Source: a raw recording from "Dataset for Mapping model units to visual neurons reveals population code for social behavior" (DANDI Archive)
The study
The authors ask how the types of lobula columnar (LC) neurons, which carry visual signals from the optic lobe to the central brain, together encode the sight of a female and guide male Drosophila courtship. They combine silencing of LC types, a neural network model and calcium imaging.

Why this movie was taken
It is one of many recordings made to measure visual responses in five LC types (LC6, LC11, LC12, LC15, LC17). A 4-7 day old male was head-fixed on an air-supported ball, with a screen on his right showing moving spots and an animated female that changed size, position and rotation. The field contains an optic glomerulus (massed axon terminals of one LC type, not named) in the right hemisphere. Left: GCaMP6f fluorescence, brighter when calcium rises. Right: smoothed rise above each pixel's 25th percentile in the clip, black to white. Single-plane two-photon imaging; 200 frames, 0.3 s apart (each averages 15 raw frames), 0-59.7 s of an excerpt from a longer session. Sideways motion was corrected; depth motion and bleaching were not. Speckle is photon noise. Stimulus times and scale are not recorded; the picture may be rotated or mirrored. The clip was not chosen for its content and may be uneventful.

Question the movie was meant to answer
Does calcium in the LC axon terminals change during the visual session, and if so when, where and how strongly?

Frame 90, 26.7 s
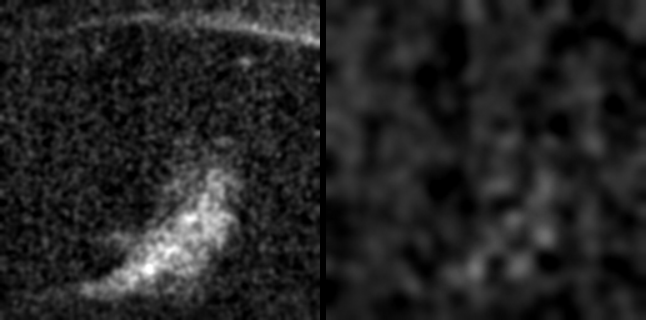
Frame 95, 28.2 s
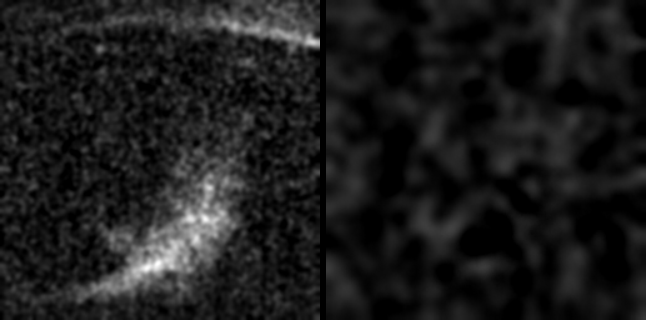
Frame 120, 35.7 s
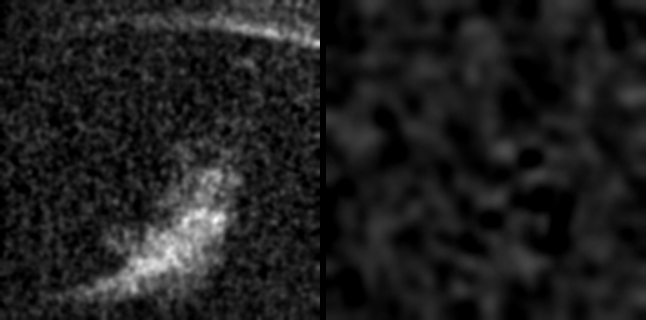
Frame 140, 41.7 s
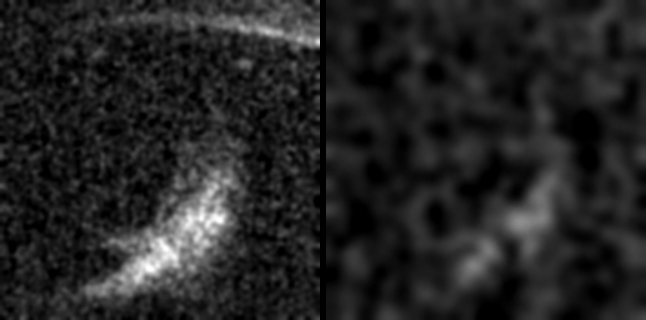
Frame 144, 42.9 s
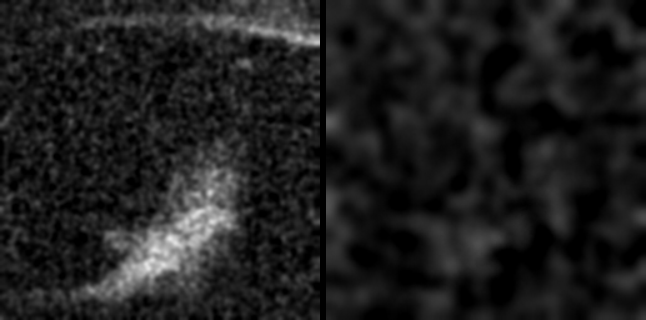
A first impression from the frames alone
The volley at 21.9 s seems to occupy the gap left inactive by the large burst. Seen: at 21.9 s the main strand runs through the inner middle, while the narrowing-end focus is not prominent. At 49.5 s this same region is close to a dark gap between the foci, the bridge and the inner edge. Inference: at least two partly complementary groups of axons may share this glomerulus and be driven by different target positions or features. LC axons in some types carry a spatial bias within the glomerulus despite no obvious retinotopy, as cited in the notes for LC6. The weaker event is near the noise, and imaging at a slightly different depth could select different terminals.

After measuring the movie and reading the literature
Two events light different strands of one glomerulus
In one fly's visual relay station, a weak half-second flicker, seen once, ran along a strand of nerve endings that was the less responsive part of a much stronger flare 28 seconds later, so different nerve fibres of the same type were probably active.

Two limits come first. The volley occurs once, in one fly, and the tests that would name its cause (stimulus times, neuron type, several planes, a calcium-insensitive marker) cannot be run here. And the gap between the foci was not inactive in the burst: at the peak it rose as much as during the volley (24.5 against 24.6 units), partly through light spilling from the foci. It was the least responsive part, not a silent one.

An optic glomerulus gathers the axon endings of one type of visual neuron, and the study read each one as a single sum. The question is whether two events used the same endings. The weak event at 21.6-21.9 s is real: a strand outlined in either of its frames reappears in the other, with a score above the whole-movie maximum in 60 of 60 shuffles. It runs along the inner middle. In the volley the strand rises three to four times as much as the burst's foci; in the burst the foci rise three times as much as the strand.

A dim copy of the burst in the same noise would give a map correlation near 0.66. The volley gives -0.15 (p 0.003). Among five lesser events in the clip it is the only one that clearly fails the one-map test; frames 20, 140 and 154 fit, and frame 91 depends on whether motion terms are removed.

Movement is the main remaining rival. A surface spot dimmed around the volley and one upper tile read a sideways shift of 0.9 px. Yet the membrane was steady, the spot does not track the strand in quiet frames, and the strand survives removal of shift, blur and ten quiet-frame components.

The best reading, about 80% likely, is that a partly separate subset of axons was active. That is inferred from the maps. Two stable groups are not shown, since later components lack clear time structure, and target position as the cause is untested.

Maps that vary from event to event are common here: in four of five other movies, 9 of 13 lesser events are not scaled copies of the largest. Depth motion and indicator saturation may add to that count. It is also expected. Wu and colleagues saw several responding axons within an LC glomerulus, and anatomy shows rough topography in some types and traces in LC6. What is left as new is a single direct comparison of two events within one glomerulus. The source passages read describe only whole-glomerulus signals. This is a sound, modest example of known biology; clustering pixels over full sessions with stimulus times would test for a hidden map.

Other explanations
Photon noise, about 2%: beaten in 60 of 60 shuffles.
Depth or local motion exposing other terminals, about 12%. For: one plane, no second colour channel, depth uncorrected, a surface spot dimmed at 73-75, a 0.9-px tile reading at 74. Against: membrane steady, spot and strand uncorrelated in quiet frames, strand survives removal of shift and blur terms and of ten quiet-frame components. The decisive test, a calcium-insensitive marker or several planes, cannot be run.
One map with changing gain, about 3%: observed correlation -0.15 against a null 5th percentile of 0.49.
A non-LC or off-target neurite in the plane, about 3%: not testable.
Display effects: the right panel saturates in the burst, so measurements used the left panel. There about 1.5% of pixels saturate at frame 167, which understates the foci, not the gap.
Stable groups set by target position, a stronger form of the best explanation, about 8%.

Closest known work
Nearest: PMC5293491 (Wu 2016; opened by passages). Same: two-photon calcium imaging of LC axons in a single plane, with looming responses in several axons that span each glomerulus (LC6, LC16), then summed; most LC types show no obvious internal retinotopy, LC9 an exception. Left as new: only that two events in one glomerulus are compared and use different parts, in one of five types, once.
PMC9849133 (Dombrovski 2023; opened by passages): anatomical axon topography in LC4, LC9, LC22, LPLC1, LPLC4 (A-P) and LC16 (D-V), traces in LC6; anatomical here, not calcium maps.
PMC7744102 (LC6, 2020; opened by passages): weak, significant retinotopic bias of LC6 axons with strong mixing; supports the note the reader cited.
PMC9651947 (Turner 2022; opened by passages): whole-glomerulus signals.
PMC8270923 (Xenopus olfactory glomeruli; search abstract only): differing presynaptic activity within one glomerulus, another system.

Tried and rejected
Rejected in the finding: that the gap was inactive in the burst. Not shown: two stable groups (no second component with its own clear time course; no recurrence).
Rejected as sole causes: photon noise, sideways shift, gain and blur, global light change (offset subtracted), one scaled burst map, quiet-frame variation in up to ten components. Weakened but not excluded: depth motion.
Raw data handling: each frame averages 15 raw frames, which hides timing within 0.3 s but cannot move signal to another place. Rigid sideways correction (up to 5 raw px) and smoothing blur the edges and fill the gap, which works against seeing a difference. The right panel's percentile baseline was avoided by using the left panel. The excerpt is 1 minute of a long session, so absence of recurrence is weak evidence.
One script failed on a typing error. Searches for functional maps within LC glomeruli found no direct report.

